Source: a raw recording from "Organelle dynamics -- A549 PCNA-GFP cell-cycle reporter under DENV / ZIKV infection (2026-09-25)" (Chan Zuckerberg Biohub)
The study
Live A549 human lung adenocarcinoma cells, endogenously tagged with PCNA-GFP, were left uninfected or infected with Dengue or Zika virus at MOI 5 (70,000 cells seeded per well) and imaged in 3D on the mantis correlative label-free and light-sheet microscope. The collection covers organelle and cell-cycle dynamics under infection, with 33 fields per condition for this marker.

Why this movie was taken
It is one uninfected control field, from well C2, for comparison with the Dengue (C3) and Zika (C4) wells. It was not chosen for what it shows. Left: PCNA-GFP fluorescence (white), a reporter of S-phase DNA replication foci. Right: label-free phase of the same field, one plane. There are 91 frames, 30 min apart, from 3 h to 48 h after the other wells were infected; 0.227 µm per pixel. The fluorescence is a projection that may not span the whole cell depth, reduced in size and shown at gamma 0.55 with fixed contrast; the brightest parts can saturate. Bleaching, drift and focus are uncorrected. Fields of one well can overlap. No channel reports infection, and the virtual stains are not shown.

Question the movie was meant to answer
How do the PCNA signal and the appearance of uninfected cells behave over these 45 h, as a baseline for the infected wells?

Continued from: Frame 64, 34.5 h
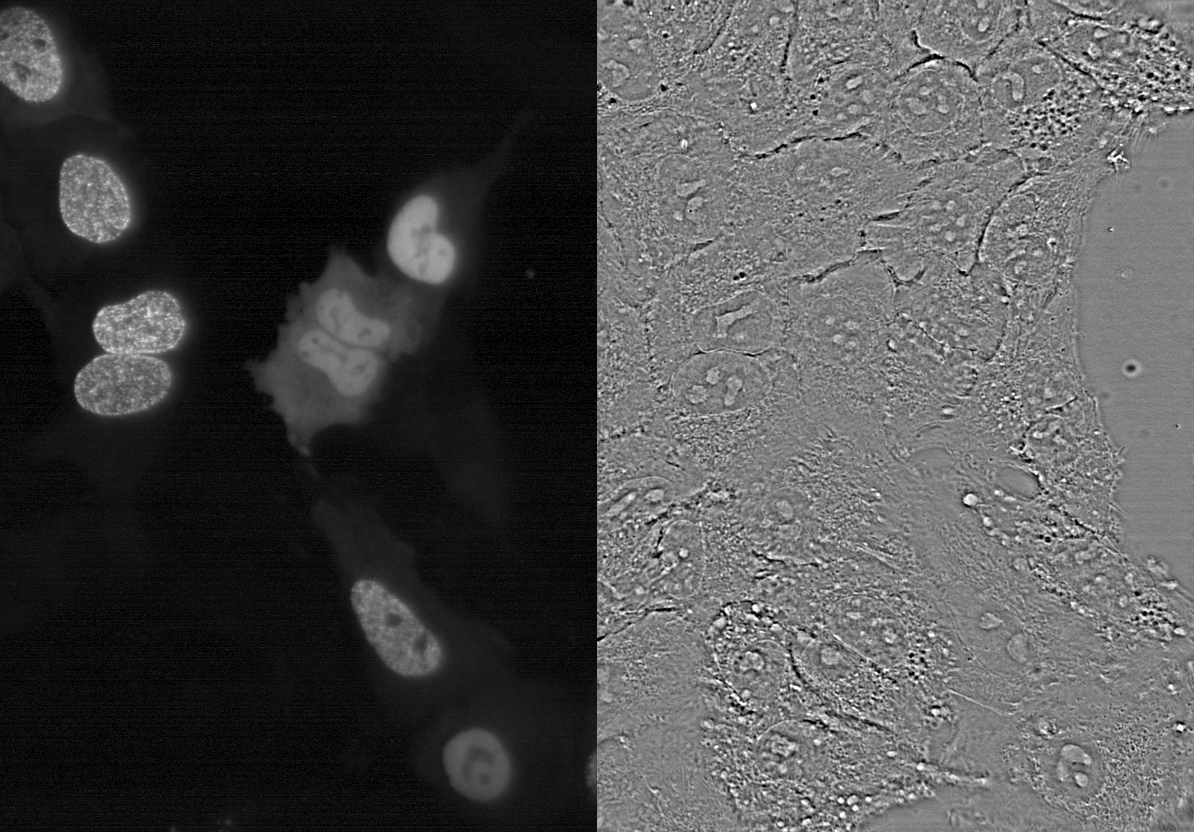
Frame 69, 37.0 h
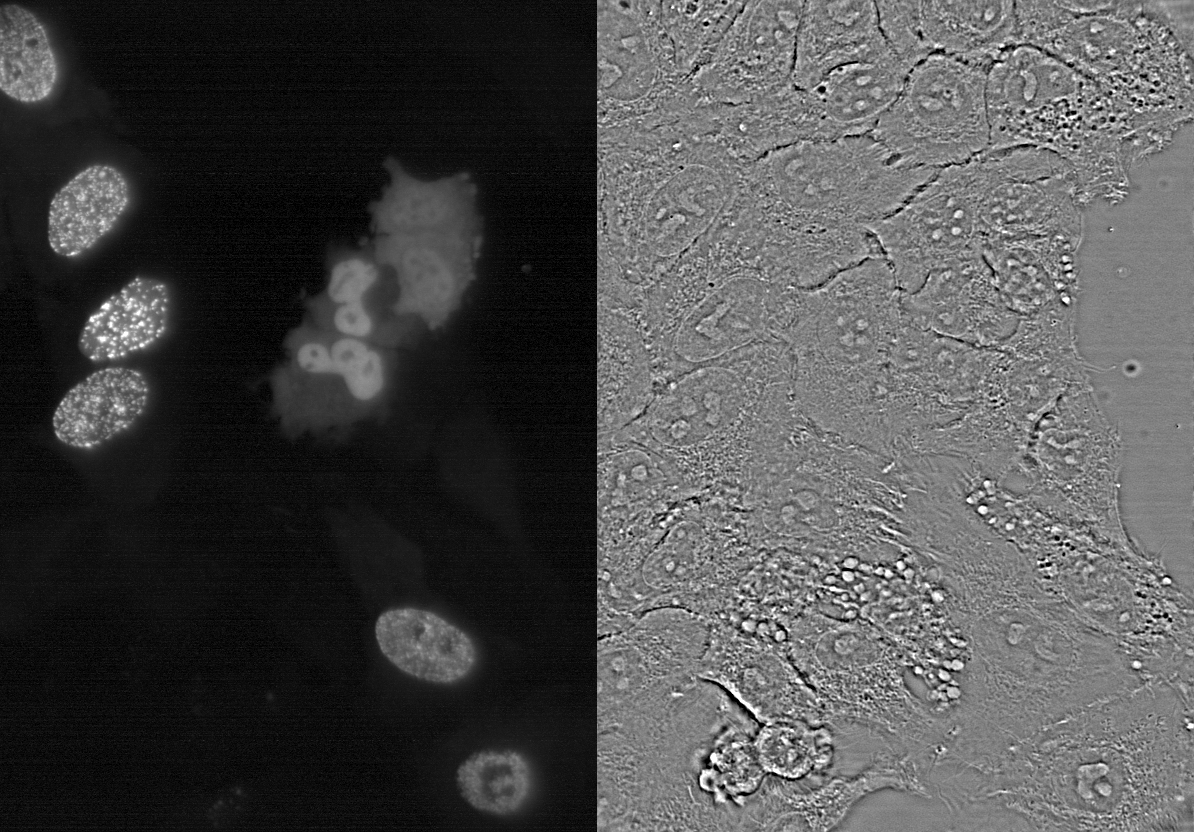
The slower of the two older sisters has divided, and its delay traces to S phase. Its G2 lasted about 2 h, like its sister's. PCNA filled the rounded cell at 35.0 h and two daughters had separated by 35.5 h. Their nuclei were barely distinguishable at 36.0 h and still stand out only modestly at 37.0 h, so PCNA re-import seems slower than in earlier daughters, although cell thickness may affect that contrast.

The pinched-lobe cell's daughters have progressively constricted their nuclei into rounded lobes, some joined by narrow necks, so their mother's odd shape has reappeared. It developed during G1, perhaps through cytoskeletal squeezing of a weak lamina.

The daughter born by 27.0 h showed clear foci by 36.0 h, after about 9 h of G1, twice its mother's and about 2 h longer than its sister's. Of the touching edge-family nuclei, one has reached large late-S clusters while the other lags in mid S.

In the lower cluster, two PCNA-poor cells rounded and divided by 36.0 and 37.0 h, producing blebbing daughters.

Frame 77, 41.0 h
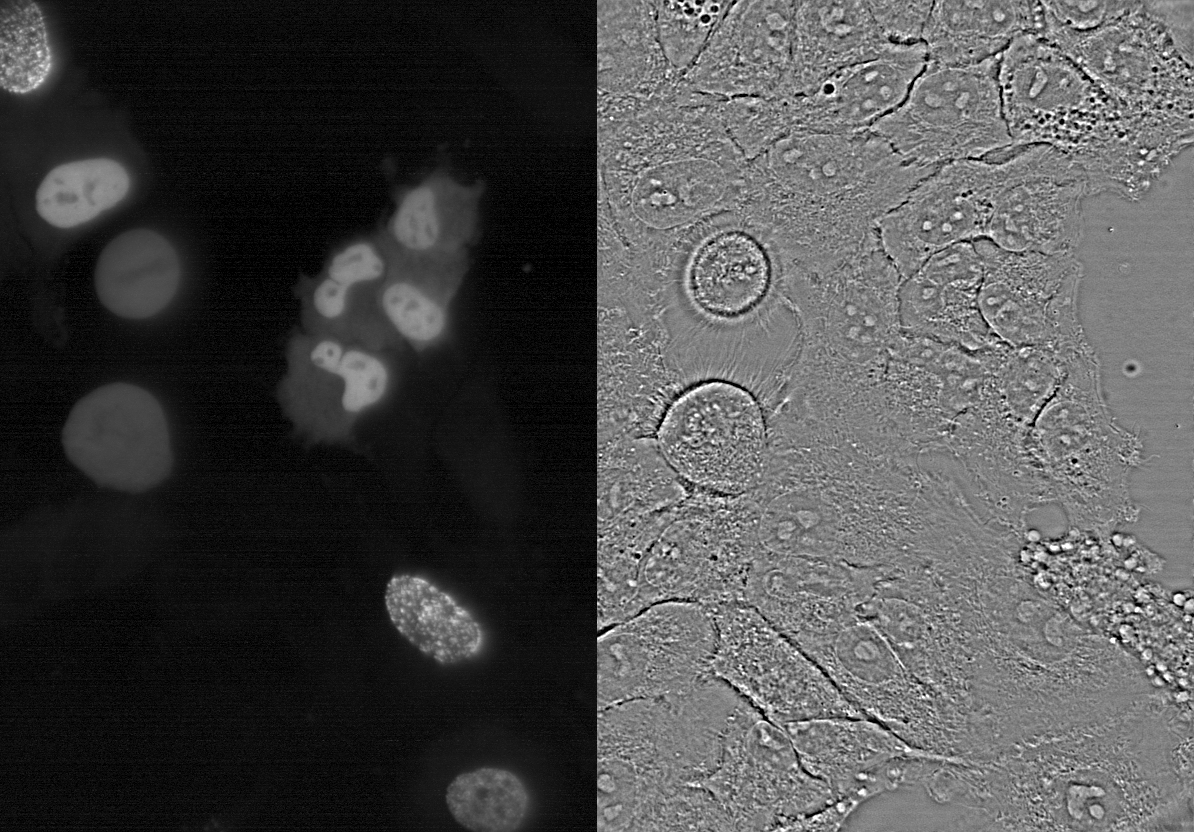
The two touching edge-family cells have finished S phase and entered mitosis almost together. The leader's late clusters were down to a few spots by 37.5 h. Its neighbour then formed large clusters and lost them by 38.5 h. Both kept diffuse nuclear PCNA until 40.5 h, but by 41.0 h they are round on retraction fibres and filled with dimmer PCNA, so both envelopes broke down within 30 min. The leader's dark bar fits a metaphase plate; its neighbour shows no clear plate and is probably in prometaphase. If they were born around 17.5 h, they spent about 13 h in S and 2-3 h in G2. A third nucleus beside them cleared its clusters between 39.0 and 39.5 h and is in G2.

In the slower older sister's daughters, nuclear PCNA rose from about twice the cytoplasmic level at 37.0-37.5 h to nearly three times by 39.5 h. The nuclei brightened a little while the cytoplasm dimmed, so slow import and cell thinning both remain possible. The lobed nuclei remain focus-free about 8.5 h after division, while the daughter born by 27.0 h develops brighter foci.

A PCNA-poor cell at the open edge had probably divided by 40.5 h, and its blebbing daughters are respreading.

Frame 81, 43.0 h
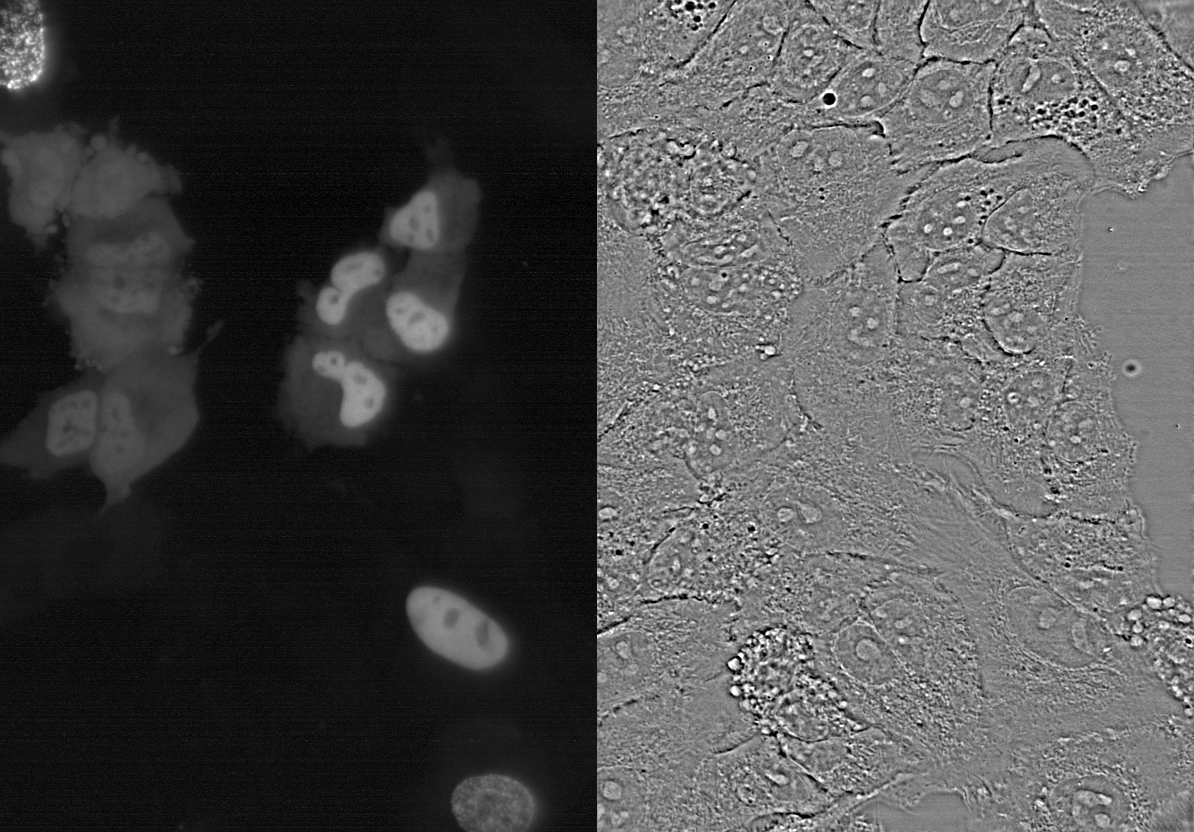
All three remaining edge-family cells in this group have now divided. The cell with the metaphase bar had two blebbing daughters by 41.5 h. Its prometaphase neighbour followed by 42.0 h, keeping the short lag. The third was in G2 for about 2.5 h. By 42.0 h PCNA filled it while it was still angular, so envelope breakdown came before full rounding. It was round at 42.5 h and had two daughters by 43.0 h.

The second pair has PCNA-enriched nuclei with clear nucleolar gaps by 43.0 h, but the first pair, though older, still shows weak contrast. Import may be slower there, although thicker cytoplasm could mask it.

A separate nucleus, probably the former migrating cell's, finished S. Its foci merged into fewer, larger clusters by 42.0 h, fell to a few spots at 42.5 h and are now gone. If so, S lasted about 12 h.

The lobed nuclei remain focus-free about 10.5 h after division. A PCNA-poor cell in the lower cluster rounded by 41.5 h and split by 42.0 h; its daughters still bleb.

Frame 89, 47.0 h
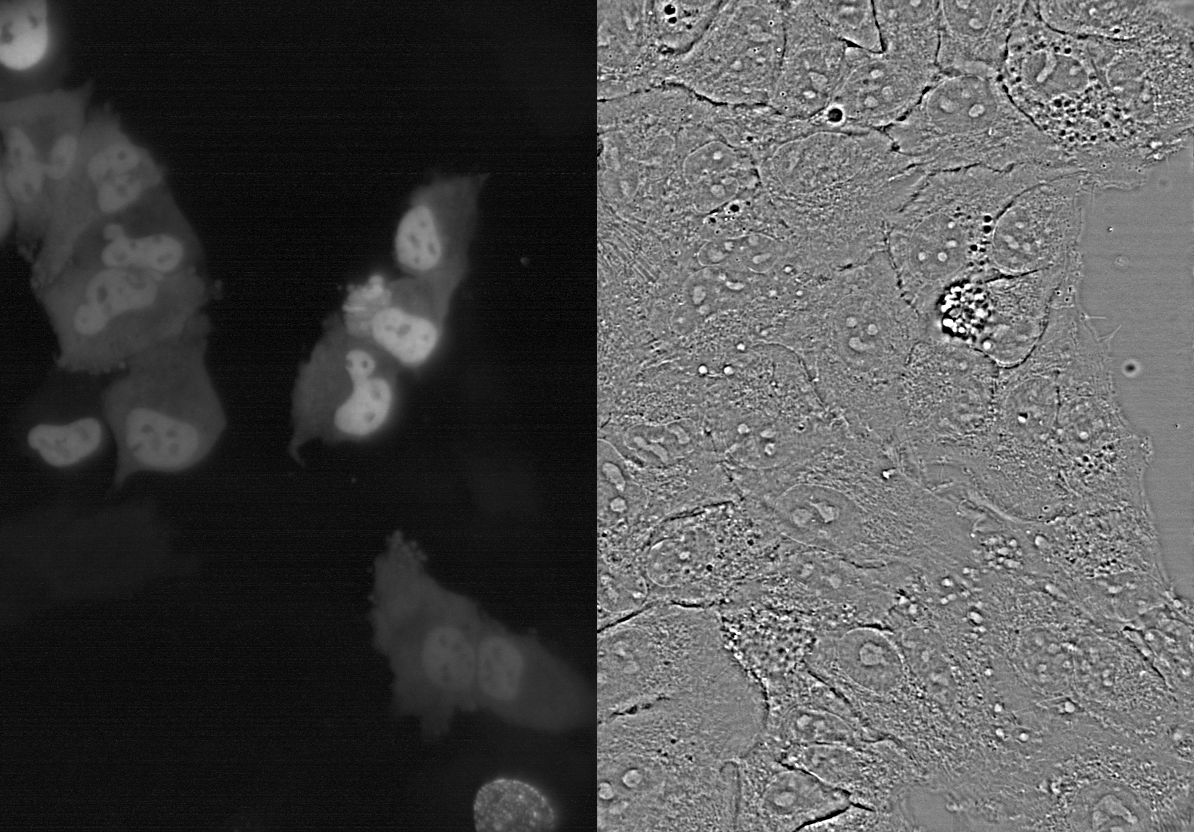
One lobed-nucleus cell has died, showing that abrupt death occurs here without virus. Its nucleus was intact and focus-free at 45.0 h, but by 45.5 h it had broken into rounded, PCNA-containing bodies while the cell shrank into a dense, granular mass. This fits apoptosis, and unlike post-mitotic blebbing it has not reversed by 47.0 h. It was one of the pinched-lobe cell's two daughters and died about 13 h after birth; nuclear damage from the constriction is one possible cause, but its lobed sister survives, still focus-free.

The probable former migrating cell left a G2 of about 2.5 h. At 45.5 h PCNA filled it while it was still elongated, so its envelope again broke down before rounding. Two blebbing daughters with re-formed nuclei were present by 46.5 h.

Most edge-family daughters now show clearer nuclear PCNA, though contrast stays low in the first pair, and several nuclei are lobed too. The nucleus at the upper corner finished S: its large clusters collapsed to a few specks between 45.5 and 46.0 h, about 18 h after its first foci at 28.0 h, the longest S phase here. A granule-rich, PCNA-poor cell rounded at 44.5 h and probably divided.

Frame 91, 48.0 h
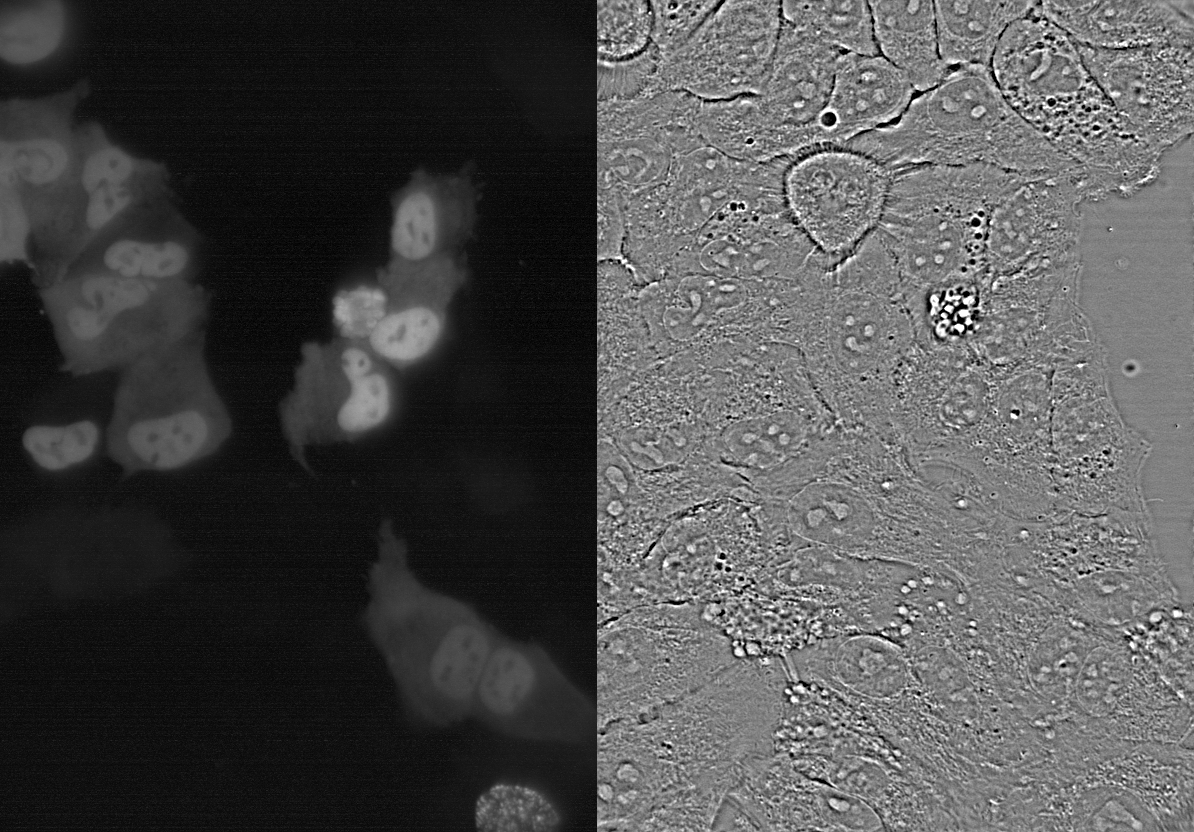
The uninfected population is still cycling and still adding mitoses at the end of the recording. The PCNA-rich cell at the upper corner entered mitosis only about 1.5 h after its last large clusters dispersed. Its nucleus was bright with clear nucleoli at 47.0 h, but by 47.5 h dimmer PCNA filled a cell already round on retraction fibres, so the envelope broke down and PCNA diluted into the cytoplasm within 30 min. A faint dark bar at 48.0 h may be the metaphase plate. A PCNA-poor cell in the main cluster rounded up on retraction fibres by 48.0 h, probably also for mitosis. In the lower cluster, thin strands join two granule-rich cells, perhaps daughters still linked.

The dead cell remains a dense mass of PCNA-containing fragments, which supports apoptosis; its lobed neighbour stays focus-free. The edge-family daughters also remain focus-free, but one nucleus lost a small lobe by 47.5 h and another changed its indentation, so these deformations are dynamic. The nucleus at the lower edge keeps its S-phase foci.

As a baseline, weak PCNA-GFP, blebbing, odd nuclei and occasional death all occur without virus.

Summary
PCNA loads onto DNA as a sliding clamp wherever forks are active, so its pattern reports each cell's phase. Uninfected A549 cells kept cycling out of step throughout. PCNA was diffuse in G1, formed fine foci in early S, then rim and perinucleolar patterns and large late clusters, which cleared within about 30-60 min. It was diffuse again in G2, filled the cell after envelope breakdown, and usually re-entered daughter nuclei within an hour.

One cell followed from birth (6.5-7.0 h) spent about 4 h in G1, 13 h in S and 2 h in G2, reaching mitosis by 26.5 h. Other G1 phases lasted about 7-13 h. S phase took about 12-18 h. G2 was usually 2-3 h but only about 1-1.5 h in two cells (3.5-4.5 and 46.0-47.5 h). Proliferation and spreading closed most gaps between cells. Cells with almost no PCNA-GFP also divided. Most post-mitotic blebbing resolved. One cell fragmented at 45.5 h, probably by apoptosis, and mitoses continued to 48.0 h.

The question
The movie answers this partly. It clearly shows how PCNA behaves in a normal cycle: S-phase foci at 3.0, 13.0, 21.0 and 34.5 h, diffuse nuclear PCNA in G1 or G2 at 13.0, 21.0 and 34.5 h, and release at mitosis at 6.5, 17.0, 26.5 and 41.0 h. It also shows that blebbing (3.0, 13.0 h), weak PCNA-GFP, lobed nuclei (13.0, 48.0 h) and occasional death (45.5-48.0 h) need no virus, so none alone indicates infection. It cannot give population rates: one field holds few PCNA-bright, partly related cells, some leave view, and uncorrected bleaching and focus limit intensity comparisons. Any viral effect requires the Dengue and Zika wells.

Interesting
1. Two older sisters entered S within 30 min of each other (15.5-16.0 h), yet replicated for about 14 and 17 h. Fork speed, origin use or replication stress may differ after a shared start. The timing is fairly secure, the cause unknown. Lineage tracking with DNA-fibre assays and a γH2AX or 53BP1 reporter could test this.

2. One nucleus became lobed in G1 and its neck narrowed during S, yet the lobe replicated and the cell divided. Its daughters became narrow-necked in G1, and one died at 45.5 h, probably by apoptosis. A weak lamina or cytoskeletal squeezing could explain the shape; a link to death is speculative. Lamin imaging, actomyosin inhibition, an envelope-rupture reporter and a caspase sensor would help.

3. Nuclear PCNA returned at different speeds after division. The slower older sister's daughters needed about 4 h (35.5-39.5 h) to reach nearly threefold nuclear enrichment, against about 2 h in the pinched-lobe daughters (32.5-34.5 h). Import may be delayed, but thick cytoplasm could mask it, so confidence is low to moderate. Volumetric nuclear-to-cytoplasmic ratios alongside an NLS reporter could distinguish these.

